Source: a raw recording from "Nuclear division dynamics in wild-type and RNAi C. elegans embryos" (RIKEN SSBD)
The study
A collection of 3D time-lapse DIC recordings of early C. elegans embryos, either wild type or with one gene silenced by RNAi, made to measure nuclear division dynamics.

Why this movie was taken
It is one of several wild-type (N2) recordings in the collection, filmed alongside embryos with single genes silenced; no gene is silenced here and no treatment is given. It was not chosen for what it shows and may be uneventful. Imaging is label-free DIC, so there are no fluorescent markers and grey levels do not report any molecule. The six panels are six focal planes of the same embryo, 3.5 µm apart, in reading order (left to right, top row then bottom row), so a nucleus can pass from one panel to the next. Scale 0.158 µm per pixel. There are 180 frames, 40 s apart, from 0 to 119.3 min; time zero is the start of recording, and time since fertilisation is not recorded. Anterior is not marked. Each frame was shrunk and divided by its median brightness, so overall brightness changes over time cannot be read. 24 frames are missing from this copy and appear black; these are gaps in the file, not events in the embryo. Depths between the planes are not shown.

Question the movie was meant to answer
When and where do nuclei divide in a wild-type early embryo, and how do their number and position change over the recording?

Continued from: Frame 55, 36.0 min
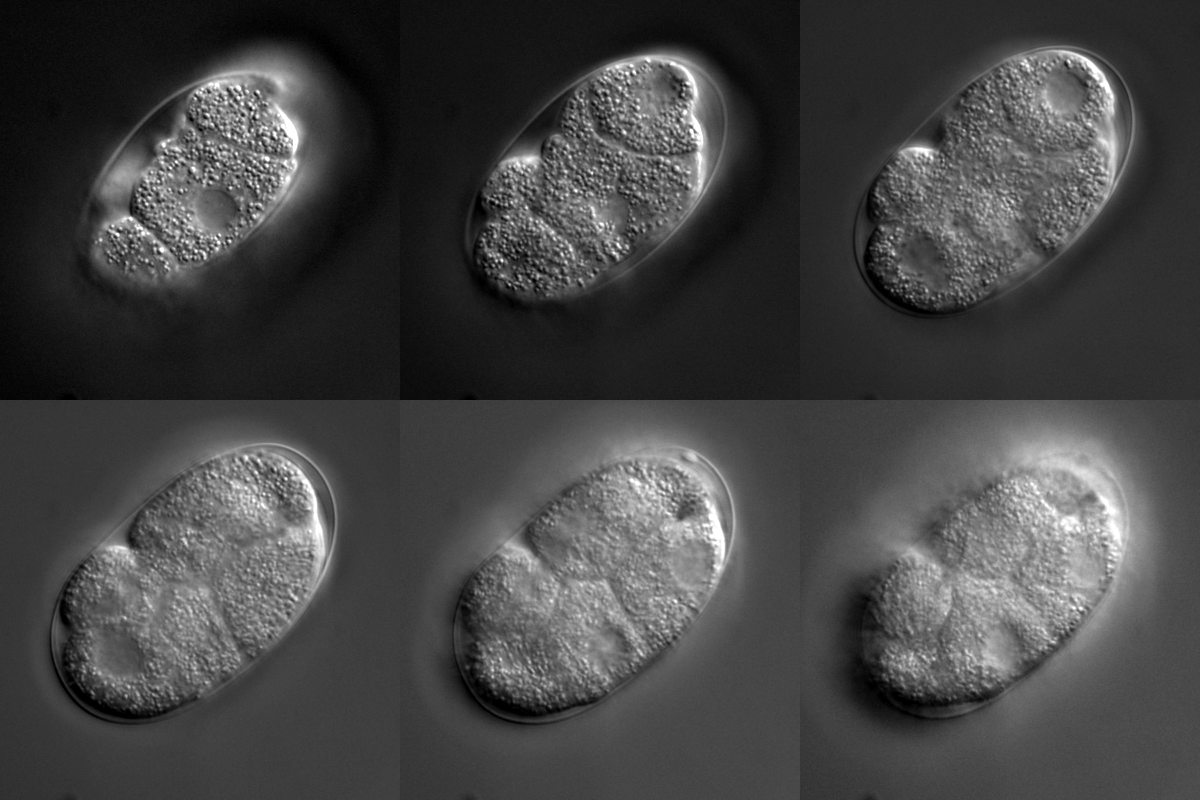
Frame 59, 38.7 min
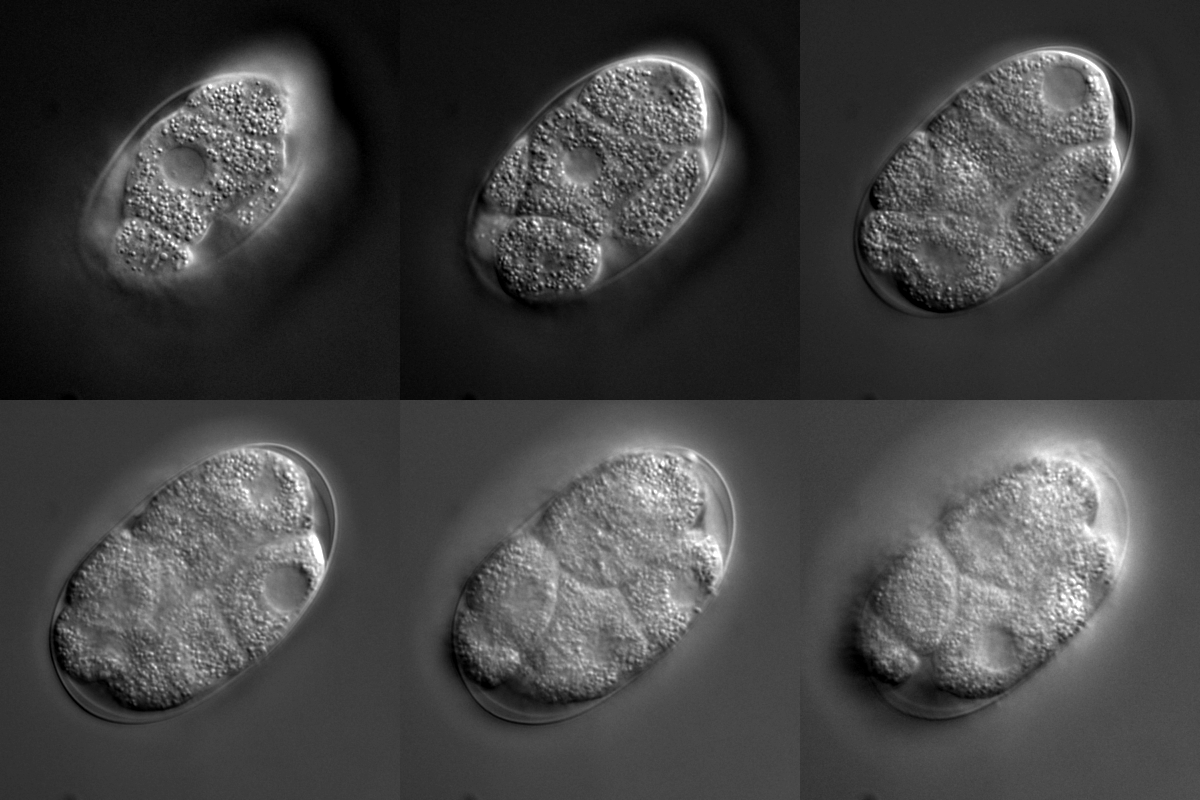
P2 has entered mitosis and is probably starting to divide, the step that would take the embryo from seven to eight cells. Its smooth nucleus is already ill-defined at 38.0 min. By 38.7 min only a ragged clear area remains, and P2 has stretched. Its larger part rounds up dorsally in the second and third planes, while a small lobe appears beside E in the fifth and sixth. This fits an unequal division into C and P3: in other wild-type embryos, P2 reverses its polarity so that P3 stays next to E. I see no complete boundary, so cytokinesis is unconfirmed.

MS and E are rebuilding nuclei, now visible in the deeper planes. ABpl's nucleus shifts ventrally, while ABar's nucleus rises from the fifth plane to the fourth and ABal's sinks. The AB cells are therefore still rearranging after their chiral skew, possibly with some roll of the whole embryo inside the shell. Their nuclei remain in interphase.

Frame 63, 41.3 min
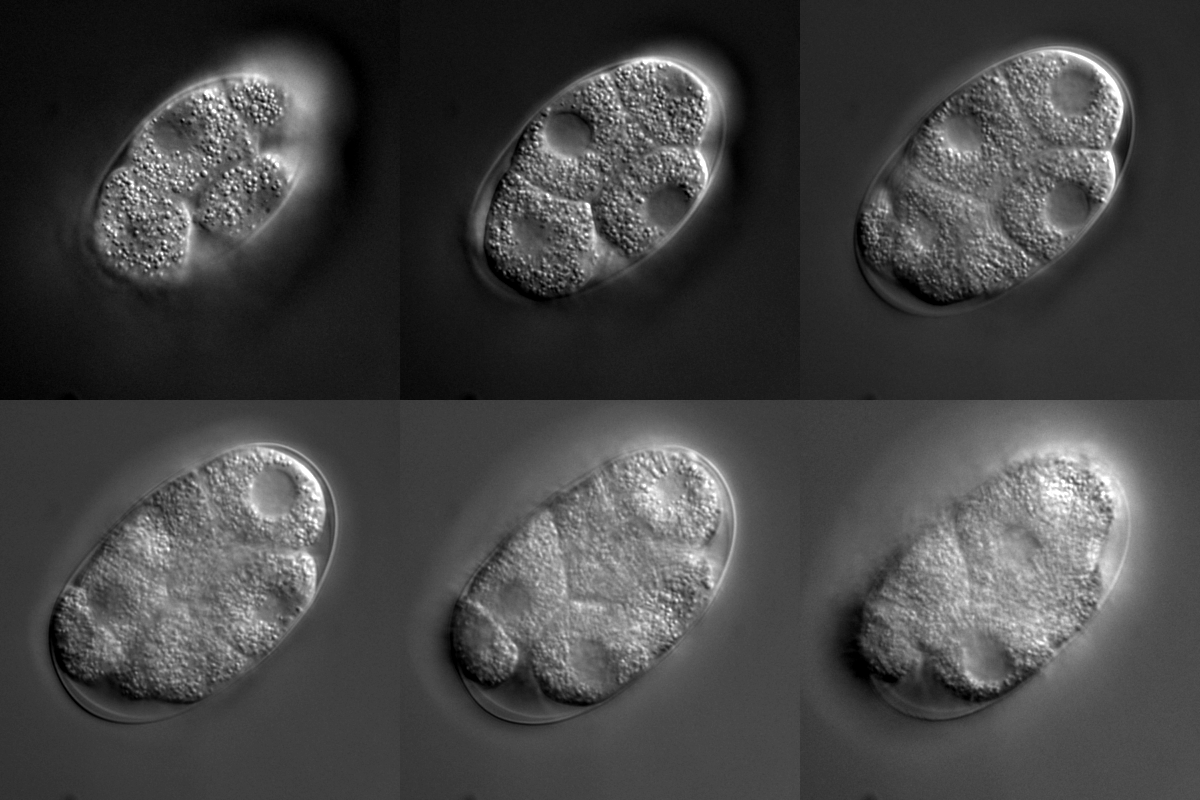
P2 has completed its unequal division, making this an eight-cell embryo: four AB granddaughters, MS, E, C and P3. The small posterior lobe beside E stands out by 39.3-40.0 min and is a separate, fully bounded cell, P3, by 41.3 min, while the much larger C spreads up into the first plane. P2's furrow therefore follows EMS's by roughly 3-4 min. C now has a soft clear area in the second plane, probably a nucleus re-forming; P3's is less certain.

The other cells are still in interphase. The AB nuclei are large and sharp, and E's and ABpr's are distinct in the deeper planes.

The whole embryo is probably rolling about its long axis. Dorsal ABar's nucleus rises into the second and third planes, ABpl's shifts ventrally, E leaves the second plane, and ABal's nucleus sinks. This coordinated movement favours a roll over independent cell rearrangement, although P2's elongation inside the rigid shell and continuing chiral shifts could contribute.

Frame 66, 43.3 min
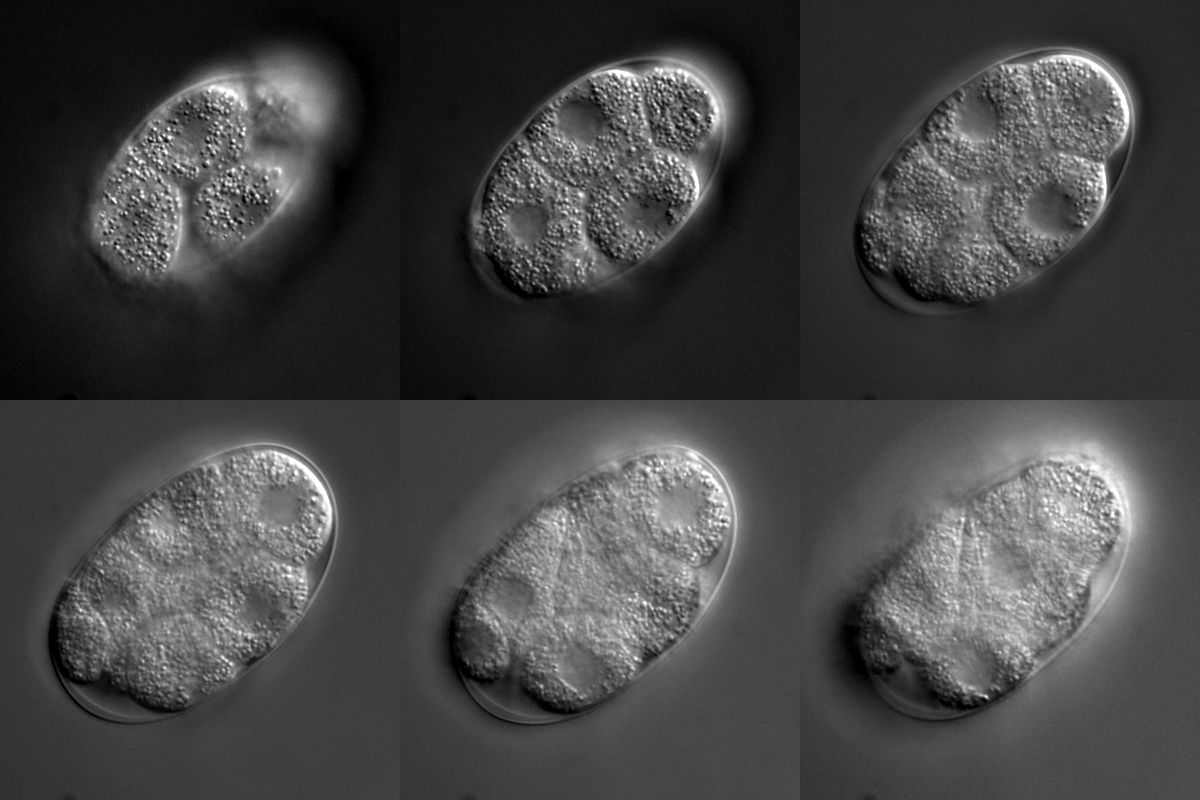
The four AB granddaughters are probably entering prophase together, opening the next mitotic wave about 11 min after their parents furrowed, but none has divided and the embryo still has eight cells. At 42.0 min ABpl's nucleus is still a sharp disc. By 43.3 min its rim is softer and granular in the second plane, though a smooth core persists in the third, and ABal's nucleus is losing contrast in the third to fifth planes. These changes could mark early envelope breakdown, but nuclei shifting out of focus would blur them too. Rounder outlines of ABpl and ABar and deeper clefts beside them favour mitotic rounding, in which rising cortical tension and pressure reduce contact with neighbours.

C is at an earlier stage: its soft clear area has become a compact, well-bounded nucleus. E keeps a nucleus in the deeper planes, while P3's remains unclear.

ABal is leaving the first plane as ABar's nucleus rises toward it, consistent with continued rolling, although rounding could contribute.

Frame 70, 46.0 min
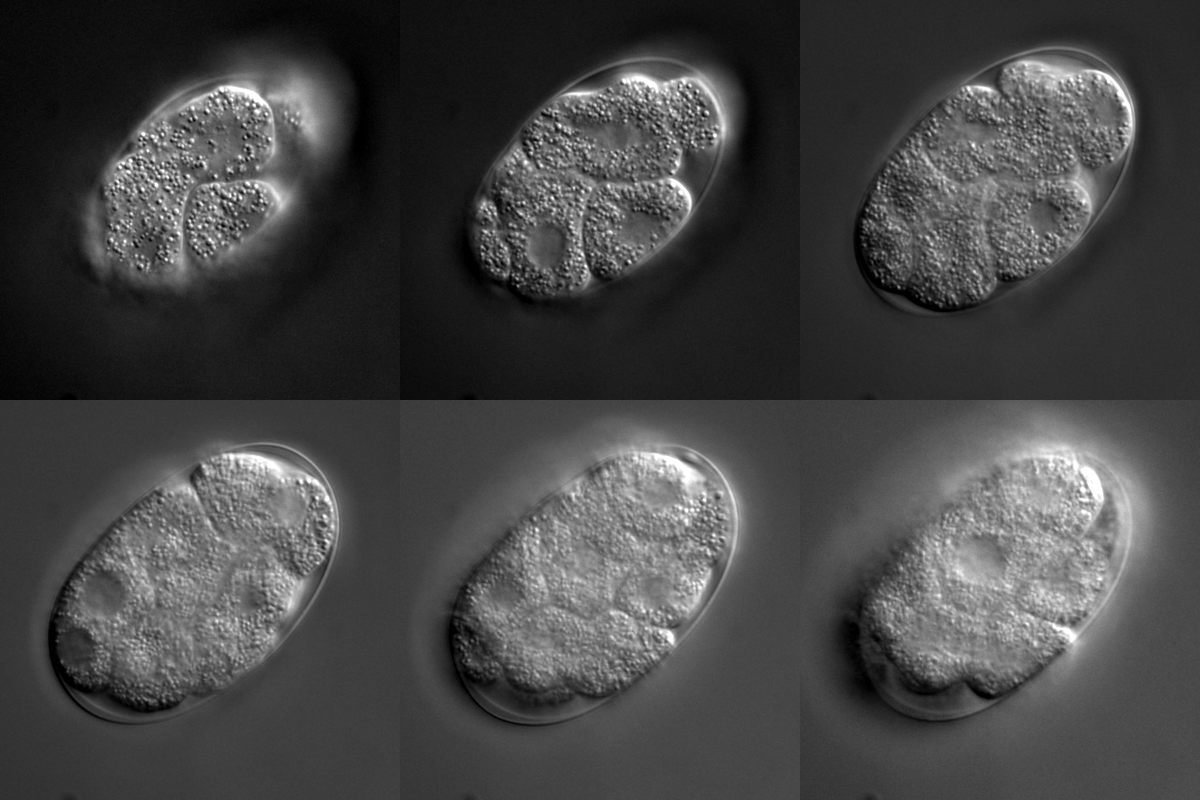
The four AB granddaughters have gone through envelope breakdown into anaphase almost together, and cytokinesis is beginning, the step from eight cells toward twelve. This supports the mitotic entry suspected at 43.3 min. ABpl's nucleus is a ragged clear area by 44.7 min. By 46.0 min ABpl has stretched obliquely across the embryo with an elongated yolk-poor zone, as expected for a lengthening spindle. ABar's clear patches recur through several planes, so its spindle probably tilts along the viewing axis. ABpr has lost its round nucleus, and a deep notch on its dorsal surface in the sixth plane is probably its furrow. ABal's boundary with its ventral neighbours has become a deep cleft, but I cannot call that its furrow.

This comes about 14 min after ABa and ABp furrowed, matching the previous AB interval. C, E and probably MS keep smooth nuclei, and P3's is now distinct, so these slower lineages remain in interphase. The stretching AB cells probably displace them inside the shell.

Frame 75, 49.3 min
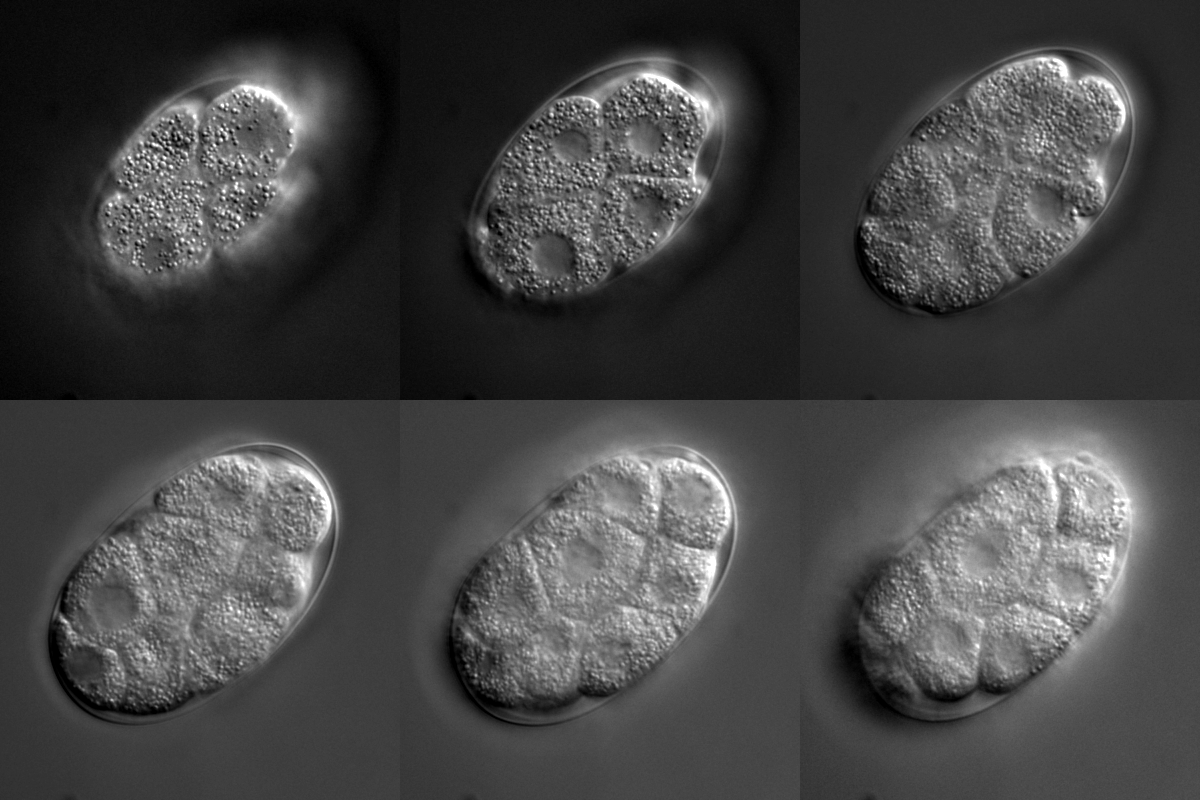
The embryo has completed its third AB-lineage division wave and probably reached twelve cells: eight AB descendants plus MS, E, C and P3. ABpl's furrow enters from the ventral side at 46.7 min and forms a full boundary by about 48 min. Its daughter nuclei re-form close to that boundary, then sharpen and move apart, probably as centrosomal microtubules centre them. ABal splits by 47.3-48.0 min; its new boundary lies anterior to the earlier ventral cleft, so that cleft was not its furrow. ABpr's dorsal cleft in the sixth plane becomes an inward boundary with a nucleus on each side. ABar probably divided along the viewing axis, since one nucleus occupies the second and third planes and another the sixth, but I cannot see their shared boundary.

The ventral cleft closes and neighbours pack together, consistent with relaxing cortical tension and renewed adhesion. MS, E and C keep large, smooth interphase nuclei, and P3 remains undivided, preserving AB's lead.

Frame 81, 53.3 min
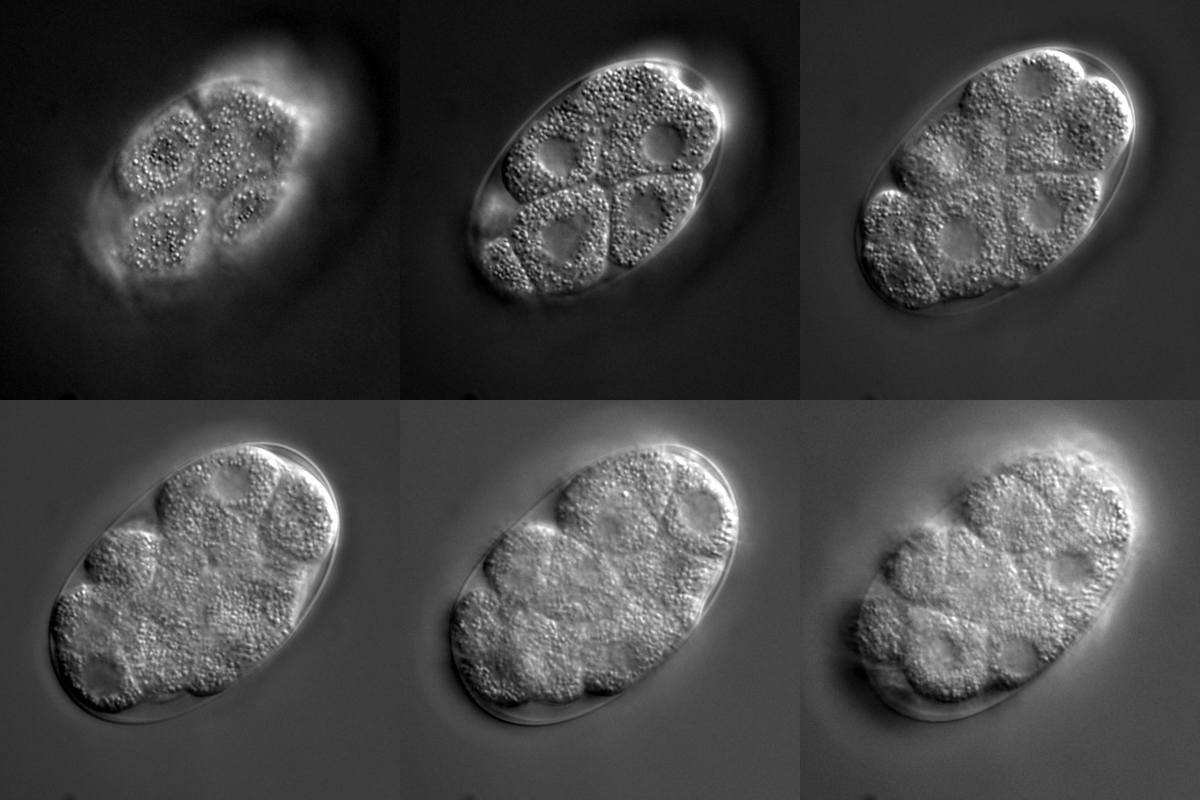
MS and E have entered mitosis, several minutes after the AB wave and about 16-17 min after EMS furrowed, and are probably taking the embryo from twelve cells toward fourteen. MS's nucleus in the deeper planes loses its edge by 50.0-50.7 min. E's is still large and smooth at 51.3 min and is gone by 52.7 min, consistent with envelope breakdown slightly later than in MS.

A ventral cleft then opens between the ABal descendants and the dividing cells behind them, deepening by 52.7 min, probably as mitotic rounding and spindle elongation reshape their contacts. By 53.3 min a second notch isolates a rounded cell in the third and fourth planes. Its position favours an E furrow, although an MS daughter squeezed outward could look similar; I cannot confirm either cytokinesis.

The AB descendants keep sharp interphase nuclei. C's nucleus is large and unbroken, and a P3-like nucleus persists posteriorly, so neither shows division. C draws away from the posterior tip, exposing a boundary with its posterior neighbour.

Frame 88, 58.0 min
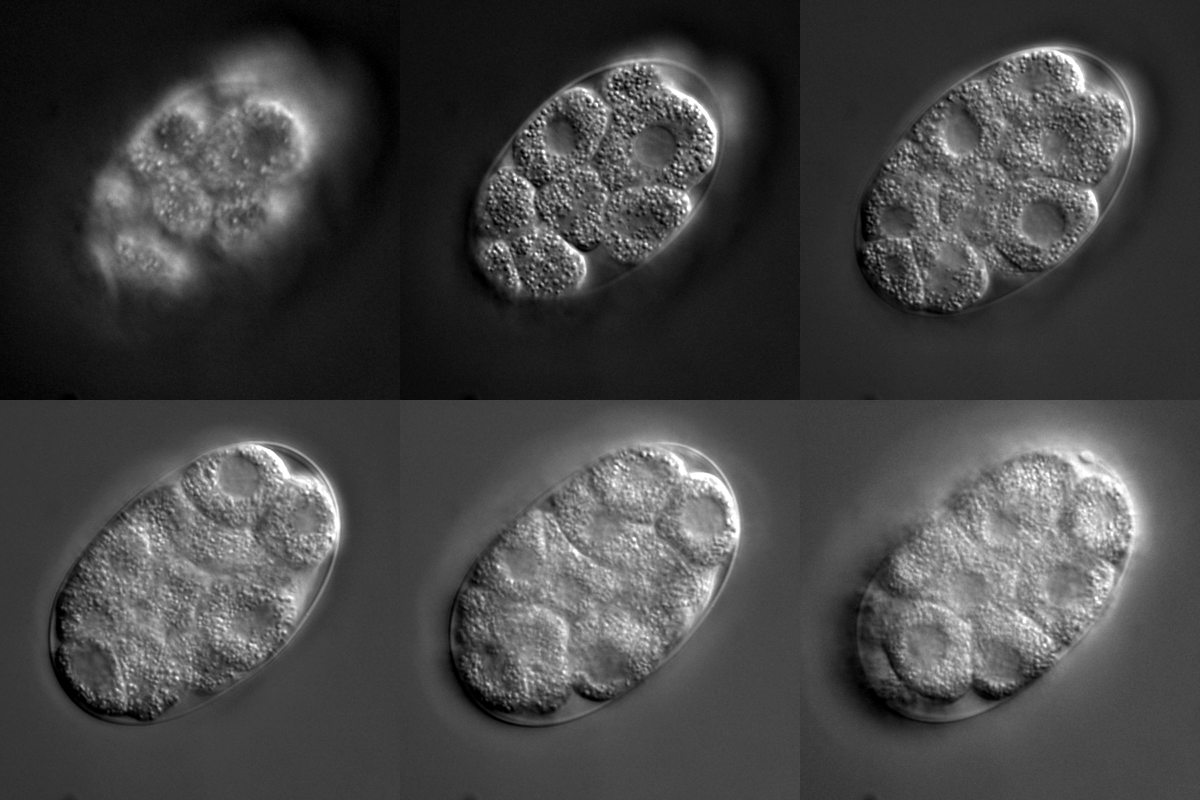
C has divided along the body axis, and MS and E have probably finished dividing too, taking the embryo from twelve cells to probably fifteen. C's large nucleus is intact at 54.0 min and loses its edge by 54.7 min, consistent with envelope breakdown. By 56.7 min C is stretched, and by 58.0 min a boundary separates Ca from Cp in the second plane, with soft clear areas in both, probably re-forming nuclei. This comes about 18 min after P2's furrow. Spindle elongation probably pushed Cp backward, opening the dorsal cleft.

The rounded ventral cell suspected at 53.3 min is now fully bounded and has a compact nucleus beside P3, supporting an E daughter, probably Ep. Boundaries and clear areas in the fifth and sixth planes fit the other MS and E daughters, though I cannot trace each one. The ventral cleft closes as these cells relax and adhere.

P3 apparently keeps its nucleus, remaining slowest. The visible AB nuclei are large and still smooth, but several of these cells are rounding, possibly ahead of their next mitosis.

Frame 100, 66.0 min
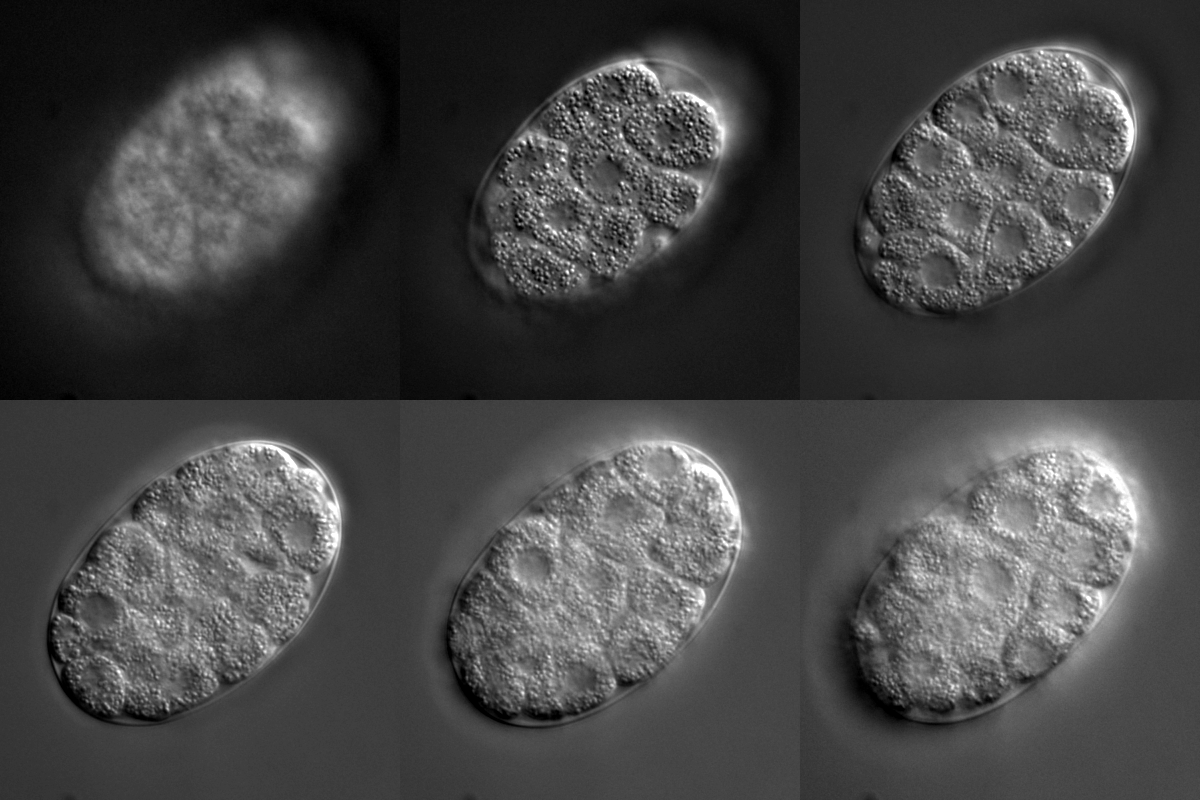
The embryo has completed its fourth AB-lineage division wave, probably turning eight AB cells into sixteen and bringing the total to 23 or 24. The rounding at 58.0 min was therefore premitotic. The large anterior AB nucleus in the second plane softens at 59.3 min and is ragged by 60.6 min, consistent with envelope breakdown; its cell stretches by 62.0 min and is two cells by 63.3 min. Its ventral neighbour loses its nucleus slightly earlier and already shows a boundary at 62.0 min, so the wave is only loosely synchronous. It follows the last AB furrows by about 15 min.

By 66.0 min, smaller daughters have smooth re-formed nuclei, and the clefts have narrowed as cells relax and repack. With no growth, each division partitions the same cytoplasm.

P3 has probably entered mitosis. Its nucleus at the posterior tip, smooth since about 50 min, is still large at 62.0 min, shrinks by 63.3-64.0 min and has lost its outline by 66.0 min. That is about 26 min after P2 divided, so the germline cell remains the slowest of its generation. Its cytokinesis is not resolved. The nucleus of Ep, by contrast, persists through the AB wave. I cannot identify E-cell ingression yet.

